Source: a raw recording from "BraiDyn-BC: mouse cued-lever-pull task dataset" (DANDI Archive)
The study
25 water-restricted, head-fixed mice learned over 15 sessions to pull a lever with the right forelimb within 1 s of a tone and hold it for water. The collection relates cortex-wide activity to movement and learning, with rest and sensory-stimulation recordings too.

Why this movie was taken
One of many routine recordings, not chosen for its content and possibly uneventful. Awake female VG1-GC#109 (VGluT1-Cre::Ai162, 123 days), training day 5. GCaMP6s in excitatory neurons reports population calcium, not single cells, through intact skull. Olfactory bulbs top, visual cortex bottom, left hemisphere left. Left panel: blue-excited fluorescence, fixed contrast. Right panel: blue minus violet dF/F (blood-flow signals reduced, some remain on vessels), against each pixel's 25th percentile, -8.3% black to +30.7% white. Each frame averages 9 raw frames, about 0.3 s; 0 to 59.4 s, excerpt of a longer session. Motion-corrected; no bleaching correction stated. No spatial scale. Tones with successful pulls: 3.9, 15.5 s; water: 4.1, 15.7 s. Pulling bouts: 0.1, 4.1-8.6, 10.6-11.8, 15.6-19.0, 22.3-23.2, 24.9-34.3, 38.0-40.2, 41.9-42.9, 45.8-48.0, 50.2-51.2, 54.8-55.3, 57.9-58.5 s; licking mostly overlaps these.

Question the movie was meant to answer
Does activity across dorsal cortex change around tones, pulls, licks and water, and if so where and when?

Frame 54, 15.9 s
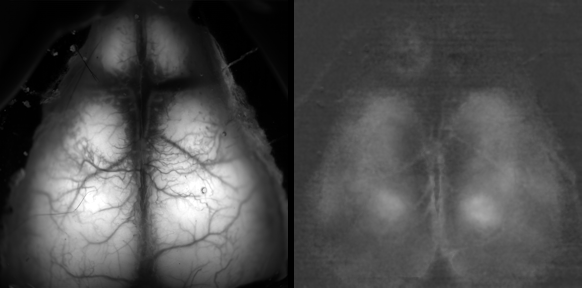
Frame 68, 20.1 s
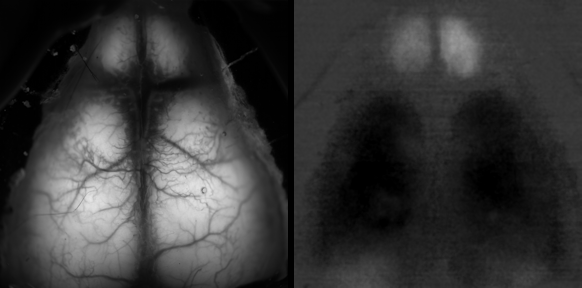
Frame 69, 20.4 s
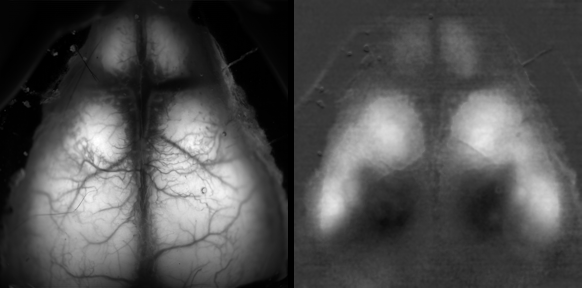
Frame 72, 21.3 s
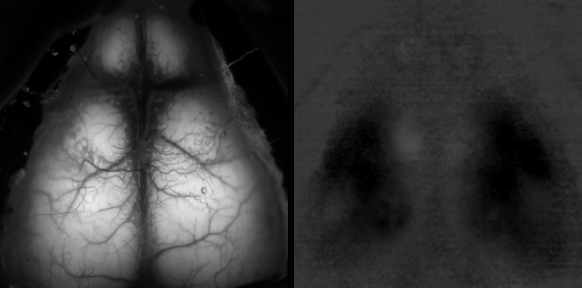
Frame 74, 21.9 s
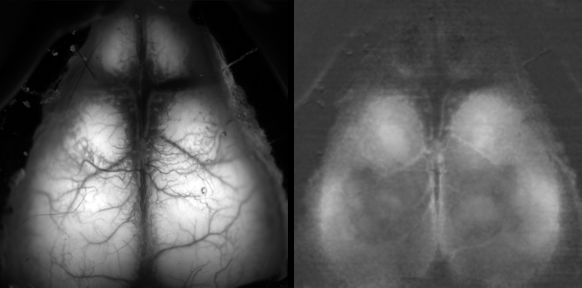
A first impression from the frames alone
The same posterolateral pocket is a peak in frontal bursts and a hole during pulling. Seen: the paired posterolateral patches lit with frontal cortex at 15.0 and 20.4 s lie in about the same place as the dark, sharply bordered pockets at 28.8, 40.5 and 55.8 s, when the limb patches and the band around the pocket are active. Limb cortex does the reverse: it is dark at 15.0 and 20.4 s. The notes name both features but do not join them as one territory reversing role. Inference: whisker and limb somatosensory cortex may form two opposed networks, with frontal cortex joining the whisker one, through cross-areal inhibition, separate thalamic gating, or alternation between whisking and limb use. Local blood-volume undershoot could deepen the hole.

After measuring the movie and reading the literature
Cortex patch bursts before pulls, then lags behind
In one mouse, a side patch of cortex (possibly whisker cortex) lights up with frontal cortex around the start of many lever pulls, then usually looks like a dark hole during pulling because its neighbours become brighter, with no clear sign that it is itself switched off.

Two needed tests are missing or failed. Whisker mapping in this mouse was uninformative, because slow waves under anaesthesia swamped both whisker trials. Whisker video was not available. So 'barrel cortex' and 'whisking' are untested, and mechanism is untouched.

Seen: a paired posterolateral patch bright with frontal cortex in bursts lies where a dark pocket appears during pulling, within about 20 pixels in frames 51, 69, 91 and 97, less well in frames 136 and 158. By a fixed criterion the hole is present in both hemispheres in 8 of 11 pull bouts, and in 7 of 7 on day 4 in the same animal. Peak and hole appear in blue fluorescence alone.

The role reversal is not supported. The pocket's bout mean falls below reference in 1 of 11 bouts, and limb falls below reference at only 3 of 10 frontal peaks (1 of 10 on day 4). Much of the limb darkness at 20.4 s comes from violet subtraction. In the main movie pocket and limb correlate positively (0.45-0.54), also after removing frontal activity; the sign turns negative only when the cortical mean is regressed out, which favours negative values by construction.

Against my own reading: on day 4 the pocket is hardly above quiet level during pulls, frontal cortex is lower in pulls than in quiet, and pocket-limb correlation is only 0.16. Three of 11 bouts lack a hole in both hemispheres. Scattered light from the bright limb patch could lift the pocket and hide a real decrease; this was not tested.

Timing: frontal and pocket half-rise lead limb in 9 of 11 onsets each, 6 and 7 of 7 on day 4, but only about 6 of 11 leads exceed one frame, and two are confounded by neighbouring bouts. Averaging nine raw frames and slow GCaMP6s blur this order but could not create the spatial pattern. The per-pixel 25th-percentile baseline sets what counts as zero, and violet subtraction deepens limb dips and peaks. A 60 s excerpt limits the counts.

Scope: one mouse, two sessions. Two other task mice lack it and a resting mouse shows only a frontal-plus-lateral arc.

Source: pull-aligned motor and somatosensory activity is reported and maps are plotted by caption, but this pocket is not described in the passages read. Nearest known is PMC5328594, which shows joint bilateral barrel and motor activity. What remains is a relative hole during pulling in one animal: known network structure clearly seen, not evidence of opposed networks.

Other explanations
1. True opposition by inhibition or thalamic gating (about 12%). FOR: negative after mean regression in both sessions and in blue alone; light scattered through skull from the bright limb patch could raise the pocket and hide a real decrease, which I did not test; day 4 pocket is nearly flat. AGAINST: raw and frontal-partialled correlations in the main movie are positive; mean below reference in 1 of 11 bouts; mean regression favours negative values by construction.
2. Blood-volume or subtraction artefact as main cause (about 5%). FOR: implied violet swings several percent at the limb patch and makes much of its darkness in bursts. AGAINST: pocket peak and relative hole survive in blue alone.
3. Pocket is not barrel field but S2 or another lateral area (about 35%, compatible with the main account). FOR: very lateral; whisker stimulation gave no reliable left focus (pocket L-R -1.4 to +1.0, a more medial site up to +1.4 in two trials), swamped by bilateral waves, although the same test found right visual cortex for left-eye light (2-3 points in 2 of 2 trials). AGAINST: bands around it fit expected limb/face/parietal anatomy (established knowledge).
4. Two different areas fused by eye (under 10%): centres coincide in frames 51/69/91/97, less well in 136/158.

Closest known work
Nearest: PMC5328594 (opened): the spike-triggered widefield map of a single barrel neuron shows barrel and motor cortex in both hemispheres, related to intracortical connectivity, with hindlimb as reference. Same: bilateral barrel-plus-motor pattern distinct from limb. Differs: spike-triggered, that example anaesthetised, no lever, no hole. Left as new: only the pull-time relative hole, in one mouse.
PMC9671502 (opened): self-initiated lever pulls; limb and motor cortex carry pre-movement signal, barrel analysed separately. Differs: decoding over seconds, no spatial hole.
PMC8285666 (opened): whisker stimulus activates whisker areas while orofacial cortex decreases. Differs: evoked decrease, another area.
PMC7332290 (opened): barrel after a vibration cue, then frontal. Differs: cue-driven, opposite order.
PMC10731520 (opened): global signal rises with whisking or forelimb movement.
PMC12307678 (opened): source.
PMC10860602 (abstract opening only): inputs behind whisking activity in barrel cortex.

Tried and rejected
Whisker mapping in the anaesthetised clip, registered by vessels (r=0.93): swamped by slow waves. White-noise asymmetry near the pocket at 39.7 s: already changing before the stimulus. Global regression as a test of opposition: negative sign appears only because of it. Burst picking in #60/#61: chose posterior visual or weak frontal frames. Onset-averaged timing alone: replaced by event counts, which weakened it. Scatter correction and whisker tracking: could not be run here.

